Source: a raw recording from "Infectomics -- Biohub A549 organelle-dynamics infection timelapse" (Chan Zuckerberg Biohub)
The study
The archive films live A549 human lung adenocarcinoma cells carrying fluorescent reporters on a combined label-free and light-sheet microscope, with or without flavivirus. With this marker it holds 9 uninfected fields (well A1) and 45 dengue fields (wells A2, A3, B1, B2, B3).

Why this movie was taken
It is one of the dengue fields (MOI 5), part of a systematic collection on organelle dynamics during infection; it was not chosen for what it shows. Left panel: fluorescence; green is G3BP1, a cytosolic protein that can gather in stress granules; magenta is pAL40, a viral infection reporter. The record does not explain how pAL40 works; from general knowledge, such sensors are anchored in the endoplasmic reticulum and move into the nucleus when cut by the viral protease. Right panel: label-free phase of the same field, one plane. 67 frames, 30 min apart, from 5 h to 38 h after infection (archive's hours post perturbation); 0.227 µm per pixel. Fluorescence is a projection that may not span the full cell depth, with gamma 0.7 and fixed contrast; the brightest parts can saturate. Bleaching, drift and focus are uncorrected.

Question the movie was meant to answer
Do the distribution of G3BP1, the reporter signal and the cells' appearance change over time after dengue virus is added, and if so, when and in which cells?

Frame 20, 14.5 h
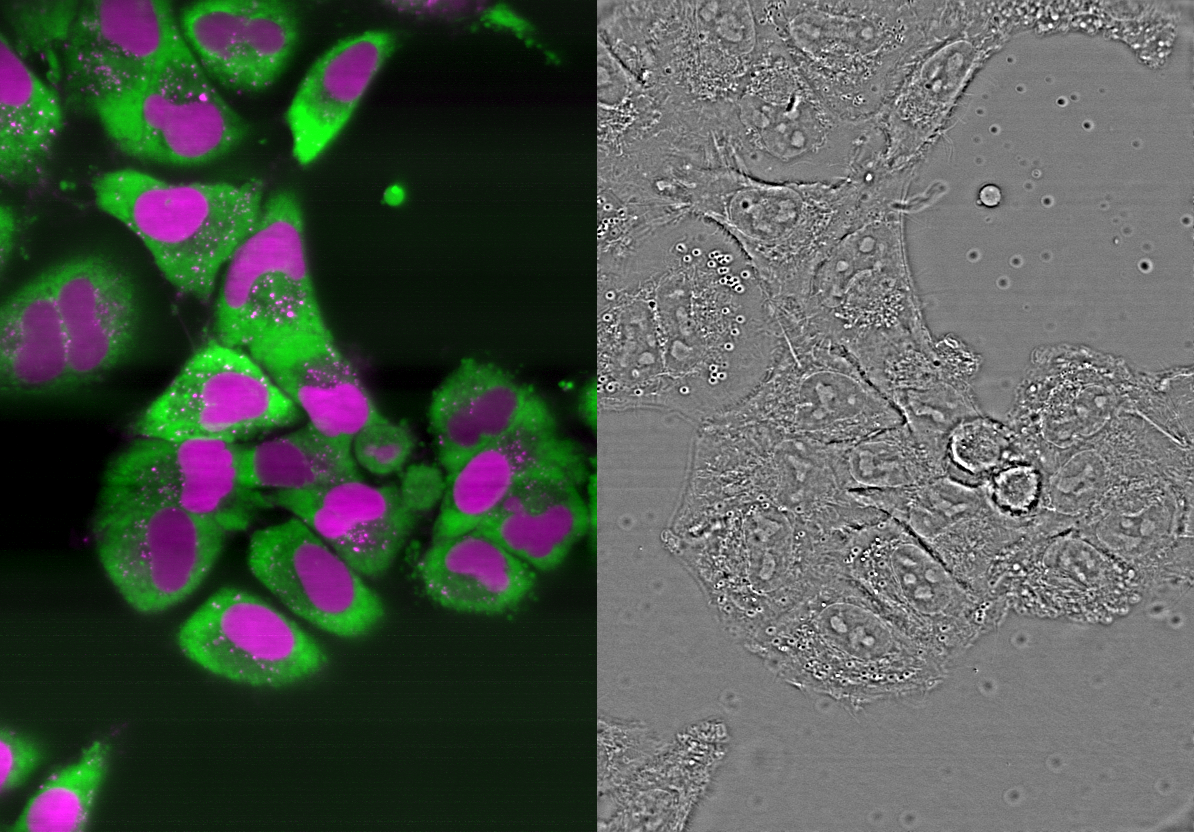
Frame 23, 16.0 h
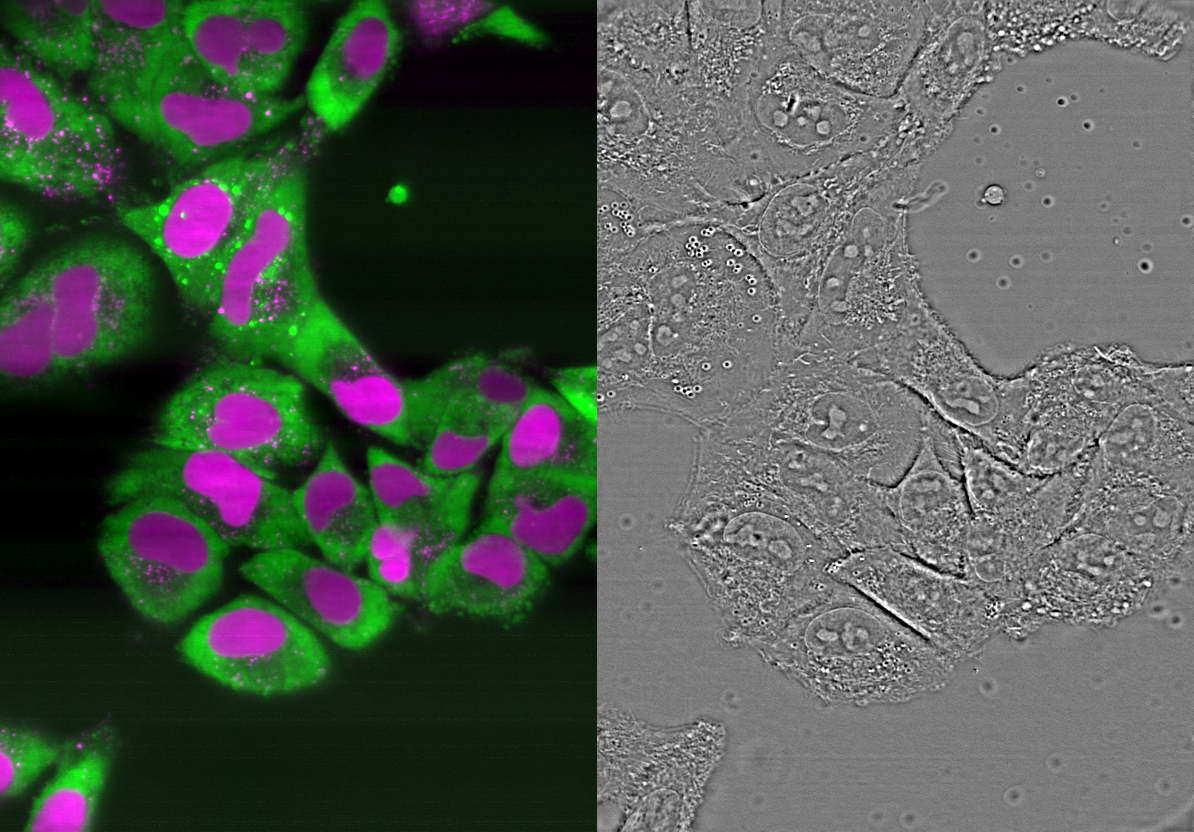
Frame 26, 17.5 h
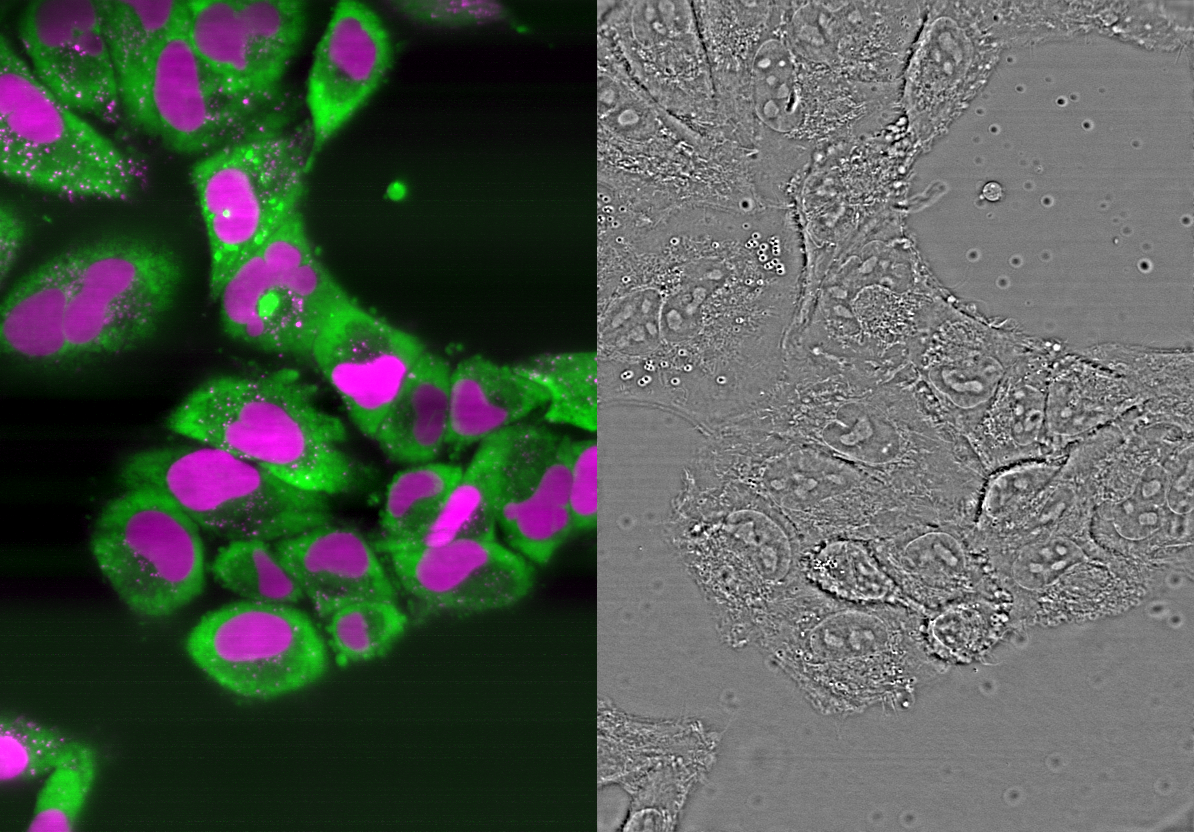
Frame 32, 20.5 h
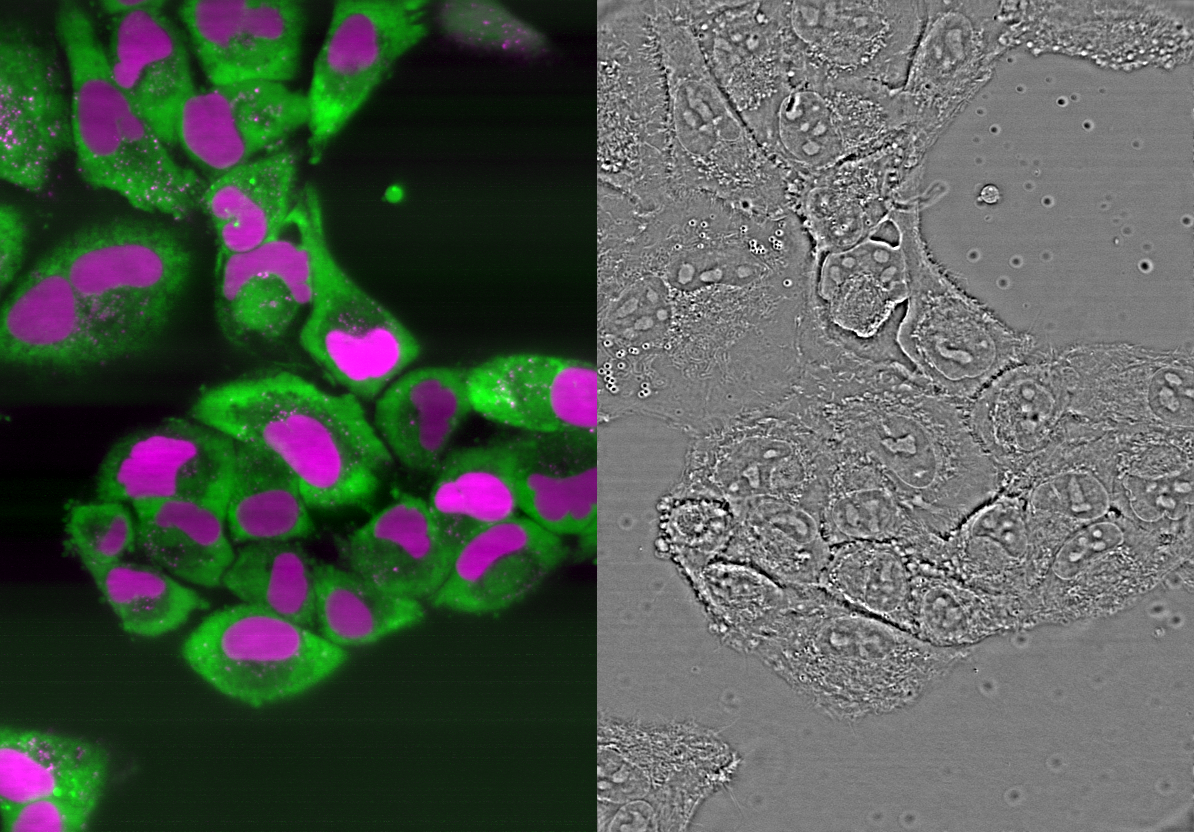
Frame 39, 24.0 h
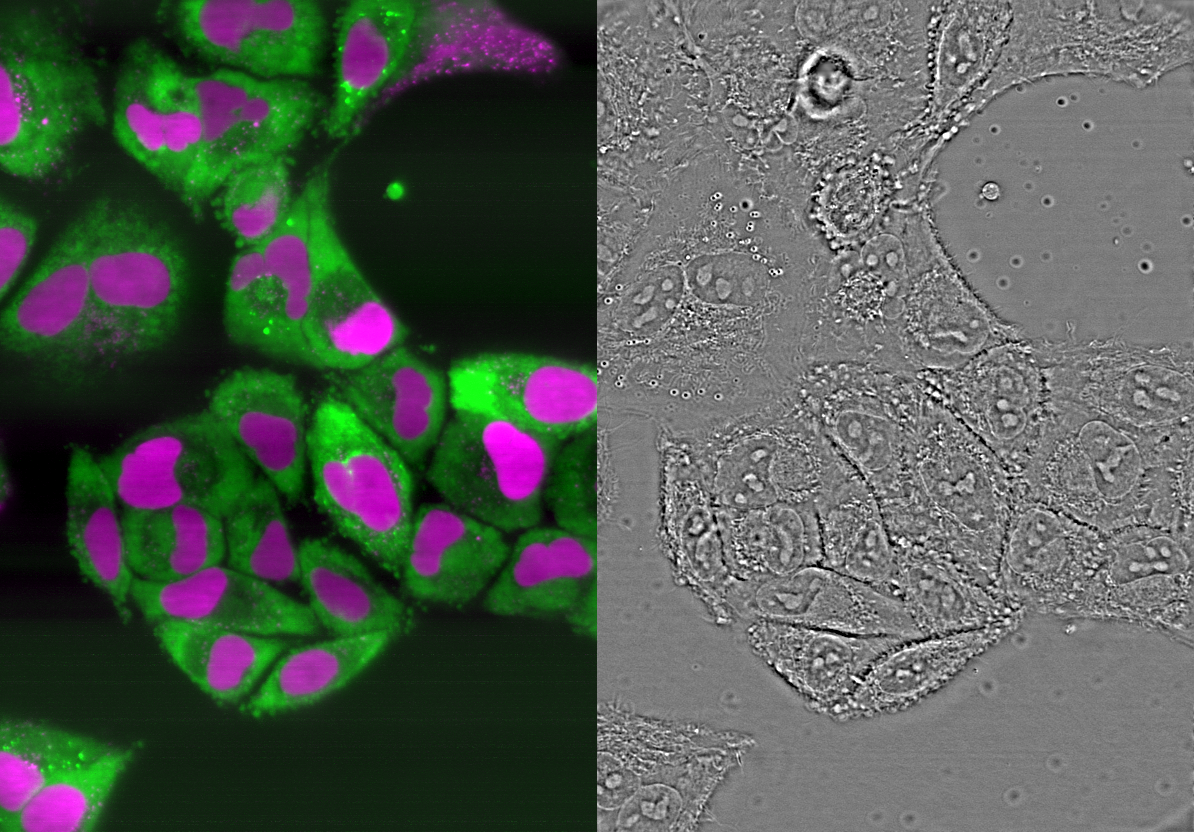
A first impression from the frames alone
A compact G3BP1 body expands into a rounded zone that stays confined in the nuclear hollow for hours. Seen: a dense G3BP1 body sits in the hollow at 16.5-18.0 h. By 19.0 h it has become a wider, smooth, rounded zone that is still recognisable at 20-21.5 h. Established: G3BP1 released from a stress granule normally exchanges with cytosol in seconds to minutes. Inference: simple dissolution should not leave a zone with a clear boundary for 2-3 h. G3BP1 may be held in a second, looser phase, in a membrane-packed or virus-remodelled domain, or in an aggresome-like mass. The earlier notes read this as ordinary dissolution. A thick dome of cytoplasm under the nuclear cap is the main dull explanation.

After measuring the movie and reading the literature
Stress protein body swells beside the infected nucleus
In one dengue-infected cell, a stress-granule protein gathers into a dense lump in the hollow of the nucleus, widens to a round zone more than twice as broad, stays distinct for about four and a half hours and then fades; two other cells showed a similar widening, but not the same sharply rounded zone.

What is not tested comes first. The movies are gamma-adjusted projections with clipped bright parts, with no volume marker, FRAP or second granule marker. Projection could add brightness wherever the cell is thicker, and saturation hides the amount of G3BP1 at 17.0-18.5 h. Neither would produce fine grains that merge into one dense body, but projection could have sharpened the wide round stage, above all at 20-21 h when the cell retracts.

What is seen, in one cell: the hollow beside the bent nucleus holds less G3BP1 than nearby cytosol at 14-15.5 h (ratio 0.45-0.65). Grains appear at 16.0 h and form a body 3.7 um across at 17.0 h. By 20.5 h it is a smooth zone 9.8 um across, distinct until 21.5 h and nearly gone at 22.0 h. Before the retraction, at 18.5-19.5 h, it is 2.5-3.4 times as bright as cytosol. The first reader's observation is therefore confirmed.

How much G3BP1 entered is less certain than my first version said. Excess over cytosol rose 14-fold between 16.5 and 19.0 h, but the reference fell by more than half; without a reference the rise is 1.6-fold. Cytosol was falling before the body formed, and the ratio rose to 2.1 again at 23.5 h with no distinct zone, so ratios alone are weak evidence. Displacement of reporter puncta is visible in a check, but the measured region moved, and puncta coincide with the body in another cell.

Repeats: I followed six cells with a compact juxtanuclear body, one here and five in well A3. Three go from compact to wider and dimmer: this one, a measured A3 cell (half area 24.6 to 37.7 um2 while peak halves) and a third by eye. One shrinks, one collapses within 30 minutes and regrows, one persists. The bounded zone is 1 of 6. I saw none in B1, A2 or one control, at 16 frames each, so neither dependence on infection nor frequency is established.

Inference: a transient juxtanuclear G3BP1 assembly that loosens before clearing. Slow dissolution in a confined hollow remains a fair rival; a second phase, an aggresome-like mass or a membrane domain are untested. The nearest paper that I opened, PMC13288479, has aggresome-like clusters at the MTOC in A549 cells infected with related viruses. What remains new is the live course of G3BP1 at such a site in dengue, not found in a limited search.

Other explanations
1. Thickness or cell shape: a permanent dome is excluded, a transient one is not. Sole cause of the wide stage 0.15; contributor at 20-21 h 0.7, since the cell retracts then. It does not explain the grains and the dense body.
2. Slow ordinary dissolution of a very large stress granule, with the outline set by the hollow: 0.35 for the stage after 19.0 h. Against it as the whole story: the reference-free 1.6-fold gain at 16.5-19.0 h. Saturation at 17.0-18.5 h hides when gain ended.
3. G3BP1 entering an aggresome-like or viral membrane domain at the MTOC: 0.3, may coexist. For: position, lobed nucleus, published clusters. No marker here tests it.
4. Late infection or approaching death: 0.3 as contributor. The cell dies about 4 h after the zone clears; one A3 cell with the widening also dies. Against: the zone clears and the cell spreads again first.
5. Display, drift or bleaching as the cause: 0.03. The nuclear reporter changes smoothly (0.55 to 0.42 over 14-22 h) while the zone rises and falls. I withdraw the earlier neighbour-cell control.
6. Effect of tagged G3BP1 level: not tested.

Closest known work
Nearest: PMC13288479 (opened in passages): WNV and ZIKV in A549 cells; replication vesicles, ubiquitinated protein and modified ER cluster at the MTOC in a vimentin cage; G3BP1 granules in about 30% of WNV cells at 24 h. Same cell line and kind of site. Left as new: dengue, live, and G3BP1 itself forming and widening at such a site; the passages read do not report that.
PMC10754076 (opened in passages): perinuclear main replication compartments, merging of ER clusters filmed for ZIKV, DENV compartments also shown. Differs: ER, not G3BP1; no G3BP match returned.
PMC5225315 (opened in passages): no stress granules in DENV-infected Huh7; cites earlier work with few, sporadically oscillating ones, so come-and-go granules in dengue are known. Differs: no juxtanuclear body in the passages read.
PMC13497286 (opened in passages): live G3BP1 in MHV and SFV; granules form and dissolve. Differs: viruses and pattern.
PMC12282152 (abstract only): SHFV recruits G3BP1 to replication sites without true stress granules.
PMC6613768 (abstract only): ZIKV redistributes stress granule proteins.
PMC9033585 (abstract only): aggresome assembly at the centrosome, no virus.
PMC8857493 (abstract only): flavivirus uses VCP-NPL4 to disassemble stress granules.

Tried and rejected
Automated searches: a check gave no output; a check was unspecific and its output was cut; a check did not return the known body as a track; a check found it (frames 25-29) but gave 29 tracks here, 45, 28 and 39 in B1, A2 and A3, and 7 in the control, none of the control ones inspected. None is used as evidence.
Red channel as thickness or displacement control: too dim and confounded by the moving region.
Neighbour patch: unusable, it rose and fell because structures moved under it.
Total G3BP1 in the body during 17.0-18.5 h: not measurable, saturated. The 57-to-801 rise is not used as a fold change, because it depends on a falling reference.
Bright juxtanuclear cytoplasm in another main-movie cell and an A3 cell: broad, not compact-then-wide; left out of the six.
My first version said that cytosol drains into the body and that organelles are displaced; both are narrowed here to suggestions.

